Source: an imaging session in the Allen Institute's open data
# A conditioned neuron in motor cortex bursts as drinking starts and rises again as it ends

For twenty minutes, one neuron in a mouse's motor cortex controlled a water port. The more active the cell, the faster the port came within reach. The port arrived on all 122 trials, which looks like mastery.

The cell's activity suggests something else. It burst when the port was pulled away, burst again just before the tongue touched the port, eased off during rapid licking, and rose once more as licking wound down. Only the first of these three peaks could help bring the water, and even that one was not needed to meet the deadline. Five other cells shared parts of this pattern. The simplest reading is that the interface had been attached to an existing circuit for starting or changing movements, and that the task gave this circuit little reason to change.

## The circuit and the task

Layer 2/3 of motor cortex combines sensory and long-range input with local recurrent activity, and passes the result to the deeper layers that send commands out of cortex. A brain-computer interface asks whether an animal can find and drive one chosen cell in this network, the conditioned neuron. In published work with this task, mice raised that cell's activity within tens of trials, while most surrounding cells changed little (Daie and colleagues, 2026 preprint). Those cells were chosen for responding only weakly at trial start, so there was something to learn.

Here, 17 hand-picked cells were imaged 125 µm below the surface of primary motor cortex in a head-fixed, 100-day-old male mouse. The mouse carried the red calcium indicator jRGECO1a under the Thy1 promoter, which labels cortical pyramidal neurons (Dana and colleagues, 2018), so these are presumably excitatory cells of upper layer 2/3. It also carried a genetic driver for noradrenaline neurons and had been injected near their nucleus, the locus coeruleus. The records name neither the injected material nor the colour measured, and nothing in them identifies these signals as noradrenergic. How much training the mouse had already had is unknown.

Each trial began with the port withdrawing, followed 0.18 s later by a go tone. Whenever the conditioned neuron's fluorescence exceeded a fixed threshold, the port stepped closer, with a delay of about 0.5 s. Nine steps, about 6 mm, had to be completed within 10 s. A lick then released water. After a reward, the next trial waited at least four seconds, and longer if the cell had not yet gone briefly quiet. The mouse drank on 117 trials; on the other five the port arrived but the mouse did not lick in time.

Activity is given as ΔF/F, the percentage by which fluorescence exceeds the cell's baseline, and changes in it as percentage points. The signals are the microscope's live readings, with no later correction for motion or background. A "burst" means a calcium transient, since spikes were not recorded. The symbol ρ denotes a rank correlation across trials. Shading in the figures is the standard error.

## Six cells respond as the port withdraws

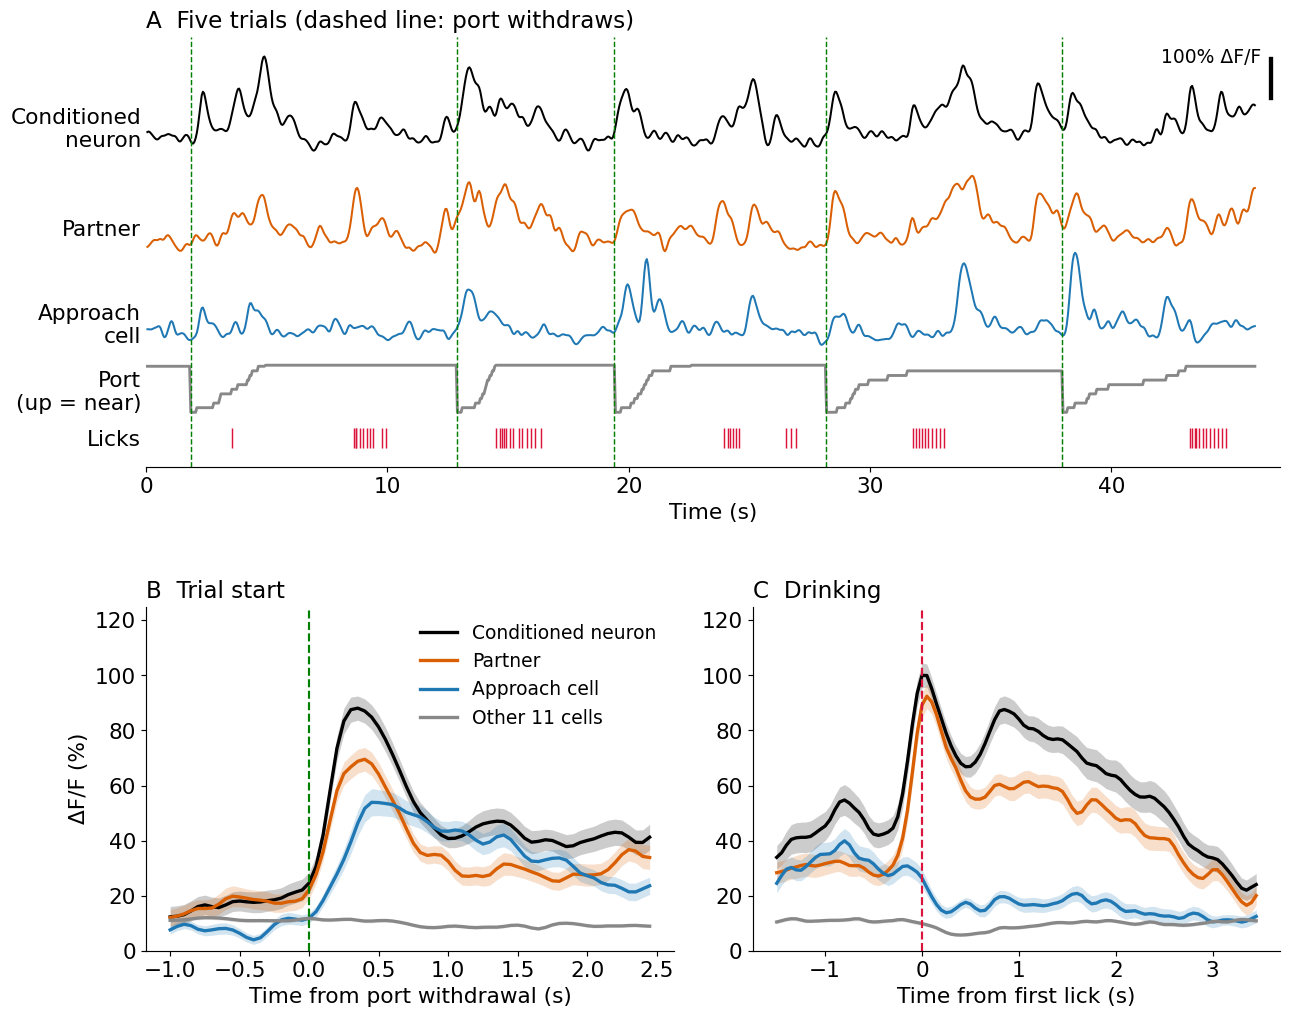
Six of the 17 cells brightened at trial start, by 5 to 60 points, beyond what time-shifted recordings produce. The other eleven changed by about 3 points or less. The conditioned neuron had the largest response. It rose by more than 25 points on 77% of trials, against 24% of randomly chosen moments, and the burst was already full-sized on the third trial.

The conditioned neuron reached half its peak 0.14 s after the port began to withdraw. A second cell, which I call its partner, did so at the same moment. A third, the approach cell, followed at 0.24 s, stayed active while the port came in, and fell away when drinking began. The three weaker cells were too noisy to rank, but all had reached half their peak by about 0.3 s.

The pair was therefore already rising before the tone sounded, although the margin is only about one imaging frame. The likely trigger is the withdrawal itself: its noise, its touch on the whiskers, or the mouse's reaction to it. The approach cell could be driven by the pair, by the tone, or by a slower part of the same movement. Calcium timing cannot tell these apart.

## The second burst belongs to the lick

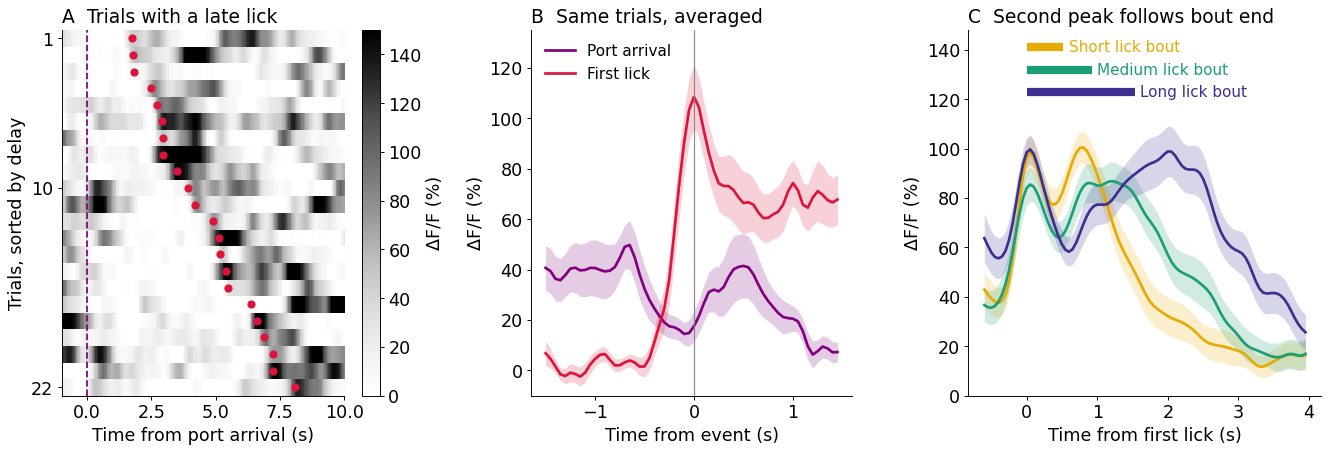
Usually the mouse licked about a third of a second after the port arrived, so success and action nearly coincided. On 22 trials, however, it let the port wait for 1.7 to 8.1 s. These lapses separate the two events.

The conditioned neuron burst at the port's arrival on only seven of these trials, enough for the small bump in panel B but not for a reliable response (12 points on average, p = 0.17). Towards the end of the wait it was almost silent, at 3%. It then jumped to 94% around the first lick, rising on all 22 trials. Its partner did the same, going from 7% to 86%. The approach cell showed no reliable rise.

The burst came before the tongue landed. It reached half its height 0.20 s before contact on these trials, and 0.13 s before contact across all rewarded trials. Since contact is what opens the valve, water cannot have started it. The cell also rose by 47 points at the onset of 33 lick bouts that released no water, although it was often already partly active then.

The pair thus marks the start of the action. Its activity could be a command, a copy of a command, or feedback from the jaw and forelimbs, which may move before the tongue lands.

## The cell rises again as licking winds down

A neuron that drives each lick should be most active when licks come fastest. This one was not. In the 50 bouts lasting more than a second, it stood at 89% at the first lick and fell to 56% about half a second later, while the tongue was making eight contacts per second. It then climbed as the licks slowed, and stood at 94% just after the last one. This was a broad swell, most of it complete before the tongue stopped.

The late peak moved with the end of the bout (panel C above). Short, medium and long bouts typically lasted 0.5, 0.9 and 1.5 s, and the average response peaked at 0.8, 1.2 and 2.0 s. Long bouts came mostly early in the session, but the link in single trials (ρ = 0.48) survived allowing for this (ρ = 0.33). True bout endings predicted activity on held-out trials slightly better than did any of 100 reshufflings among neighbouring trials. In the partner the effect was weaker and only marginal.

The depth of the trough is less certain than the timing, because other cells dim slightly at the same moment. Correcting for their average dimming leaves both peaks standing. Correcting by the most strongly dimmed cell turns the second peak into a plateau.

Other work has found that cerebellar Purkinje cells ramp up before both the start and the end of lick bouts (Gaffield and colleagues, 2022), so parts of the motor system do mark these boundaries. My guess is that this cortical cell takes part in the transitions, such as setting the posture to drink and then swallowing or settling back, while brainstem circuits run the licking rhythm.

The cell's activity was not concentrated where the interface could use it. The port's journey took up 32% of the time and held 28% of the cell's above-threshold signal. Another 62% came between the reward and the next trial, a period that made up 53% of the time. That activity had a cost, because the next trial waited for silence. The pause after reward ranged from 4.2 to 10.6 s and was longer when the cell had been more active (ρ = 0.67).

## The start burst bought speed, but rest was enough for success

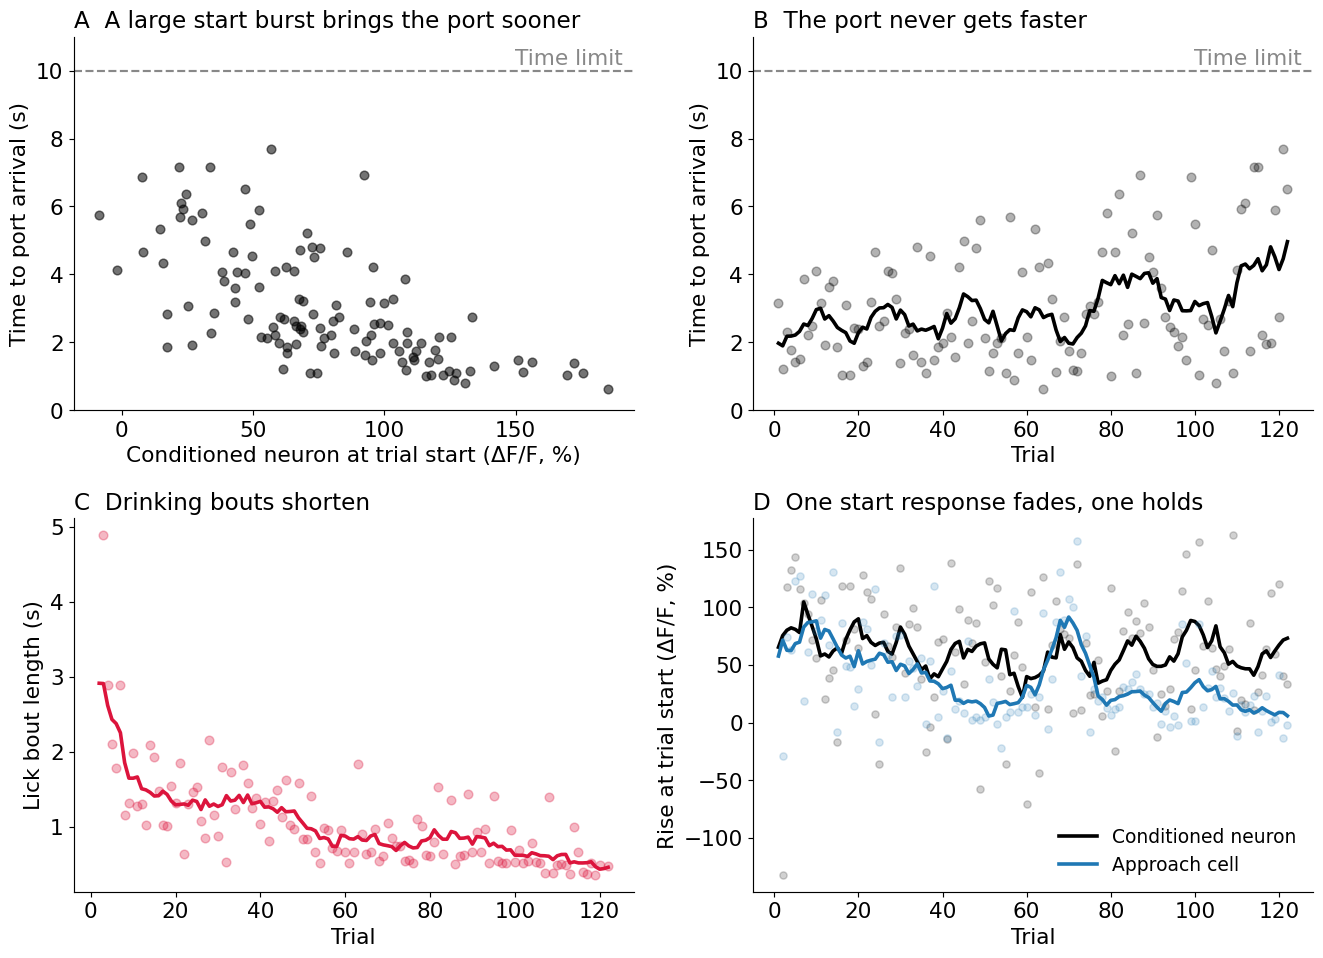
The port took a median of 2.5 s to arrive, and the height of the start burst strongly predicted how long (ρ = −0.71, panel A). The third of trials with the largest bursts took 1.5 s and the third with the smallest took 4.2 s. This is expected from the wiring. The burst accounted for roughly half of the variation in pace, and activity in the following second mattered about as much.

The deadline, however, was never in danger. The threshold sat so close to the cell's resting brightness that measurement noise, perhaps with some weak activity, crossed it 39% of the time while the circuit was at rest. Rest here means the quietest quarter of the session, judged from three other responsive cells. During such periods the real port still crept forward at 1.3 steps per second, enough to arrive in about 7 s.

A simulated port, which predicted arrival on held-out trials with a median error of 0.24 s, gives the same answer. Fed the real activity, it arrived in a median of 2.25 s. Started at random moments in the session, it took 2.6 s, a small but detectable loss (p = 0.02). Removing the start burst cost about a second. Fed only resting stretches, it took about 6 s and still met the deadline 98% of the time.

A perfect arrival rate is therefore no evidence here that the mouse controlled the cell on purpose. The cell's activity set how soon water became available, but hardly whether it did.

## The start burst held steady while the approach cell faded

The port never got faster (panel B). There was no trend over the first 40 trials (ρ = 0.02), the period in which published mice improve. Across the three thirds of the session, mean travel time lengthened from 2.5 to 2.9 to 3.6 s. Part of this slowing may be optical. The cell's resting brightness sank by about 3%, which matters with so low a threshold, and the trend was no longer significant once this was allowed for.

The cell's first two bursts were stable. Its rise at trial start was 64, 53 and 64 points in the three thirds, and its level at the first lick was 87%, 94% and 90%. Meanwhile the typical drinking bout shrank from 1.4 to 0.8 to 0.5 s (panel C), as expected of a mouse growing less thirsty. The burst that opens a bout thus seems indifferent to how long the bout will be.

Its activity one to three seconds after reward did change, from 51% at first to 108% on trials 31 to 40. The published study also found growth after reward, but here it is weak evidence of learning. There was no trend over the first 30 trials (ρ = 0.12), the partner rose too (from 44% to 78%), and by the last ten rewards the conditioned neuron was down to 35%. A passing change in the mouse's state or movements would explain it as well.

The approach cell's early response at trial start fell from 57 to 35 to 20 points (ρ = −0.37, panel D), and late in the session it peaked later. Its resting brightness was steady, which argues against bleaching or loss of focus. The three weaker members also tended to fade, and the weakest responded almost only in the first third. For nine trials in mid-session the approach cell's response returned to 92 points, against about 20 before and after, and one other member revived with it. I noticed this episode only after the fact, and it included one of the session's largest brain displacements. A plausible guess is that the approach cell follows the vigour of the mouse's reaction, which declined with satiety and revived during a restless spell. No measure of pupil or body movement was available to test this.

## The previous trial leaves little trace

The conditioned neuron's start burst varied widely, but the preceding trial did not predict it. It was unrelated to that trial's travel time, lick delay, bout length or start burst, and to the length of the pause (all correlations within ±0.11 after allowing for time in the session). The cell gave no sign of repeating what had just worked or of compensating for a slow trial.

One other responsive cell may carry some history. Its start response was smaller when the conditioned neuron had been more active after the previous reward (ρ = −0.34). This was the strongest of 60 comparisons, and it weakened to −0.23 once pause length was allowed for, so it is only a lead. The gap of at least four seconds probably erases most short-lived adaptation before the next trial begins.

## The responsive cells also fluctuate together beyond the task

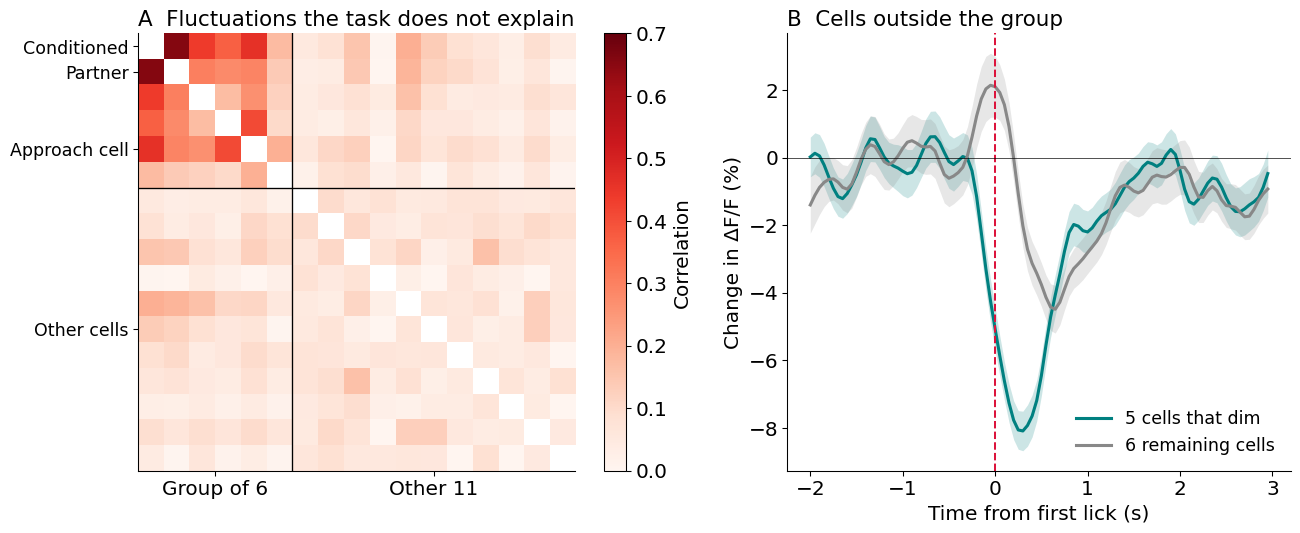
Task events and licks predicted 35% of the conditioned neuron's variance on held-out trials, 28% of the partner's and 19% of the approach cell's. Most of their activity was therefore unexplained, and much of that remainder was shared (panel A). With the predictable part removed, the six responsive cells still correlated with each other at 0.29 on average, against 0.06 with the other eleven, although the loosest member followed the conditioned neuron no better than some outsiders did. The conditioned neuron and its partner correlated at 0.66, where time-shifted traces stay below about 0.07. That link was present in both halves of the session.

The core of the group predates the day's conditioning, though earlier training could have shaped it. In 27 s of spontaneous activity recorded beforehand, the conditioned neuron correlated at 0.80 to 0.83 with its partner, the approach cell and one other member. So short a sample holds only a few events, but these cells already shared them.

A glow common to the whole field does not explain the group: removing the average of the other eleven cells left the pair's correlation at 0.64. Measured brain motion predicted 14% of the conditioned neuron's variance on its own, but added only 2 points to the task events. The pair's frame-to-frame noise was nearly independent (0.05), so they are not the same patch of image counted twice. Without pictures of the cells I cannot rule out that they are two parts of one neuron, or that a weak member picks up light from a strong one.

The likely mechanism is common input, perhaps reinforced by connections within the group. Movement-related activity is widespread in the mouse brain and especially strong in motor regions (Wang and colleagues, 2025), and unmeasured fidgets or changes in arousal could drive all six cells. One consequence is that cells with no link to the port looked as if they controlled it. The start bursts of the partner and the approach cell each predicted travel time (ρ = −0.39), yet neither added anything once the conditioned neuron's burst was known.

## Cells outside the group dim as drinking begins

Task events explained at most 4% of the variance of any of the other eleven cells. Their clearest response was negative (panel B above). Five dimmed by 4 to 12 points, starting just before the first lick, reaching a minimum at about 0.3 s and mostly recovering within a second. The remaining six, taken together, showed a shallower and later dip.

Local inhibition recruited by the active group fits this poorly. The five cells rarely burst, so they had little visible activity to lose, and they sank below their resting brightness. The dip was no deeper when the conditioned neuron's burst was larger (ρ = 0.11), and it averaged less than one point during the strong burst at trial start.

More probably the brain moved as the mouse started to lick, or background fluorescence fell. The brain did shift in depth during drinking. The size of that shift did not predict the dimming from trial to trial, but motion was sampled only once a second, too slowly to clear it. The dimming is real as a signal and may not be neural.

## What the session shows

In this one mouse, a conditioned neuron in upper motor cortex belonged to a small group of cells that were already active together. It responded to the withdrawal of the port, burst just before the first lick landed, and rose again as drinking ended. The interface turned the first of these responses into speed and the lingering activity after reward into waiting time. Because the cells were hand-picked, six of 17 is not an estimate of how common such cells are.

The lack of improvement does not contradict reports of rapid learning in this task. This cell had a strong start response from the outset, and its threshold let even rest earn water. My guess is that a circuit needs a real difference between success and failure before it will single out one of its cells, and that this session supplied almost none.

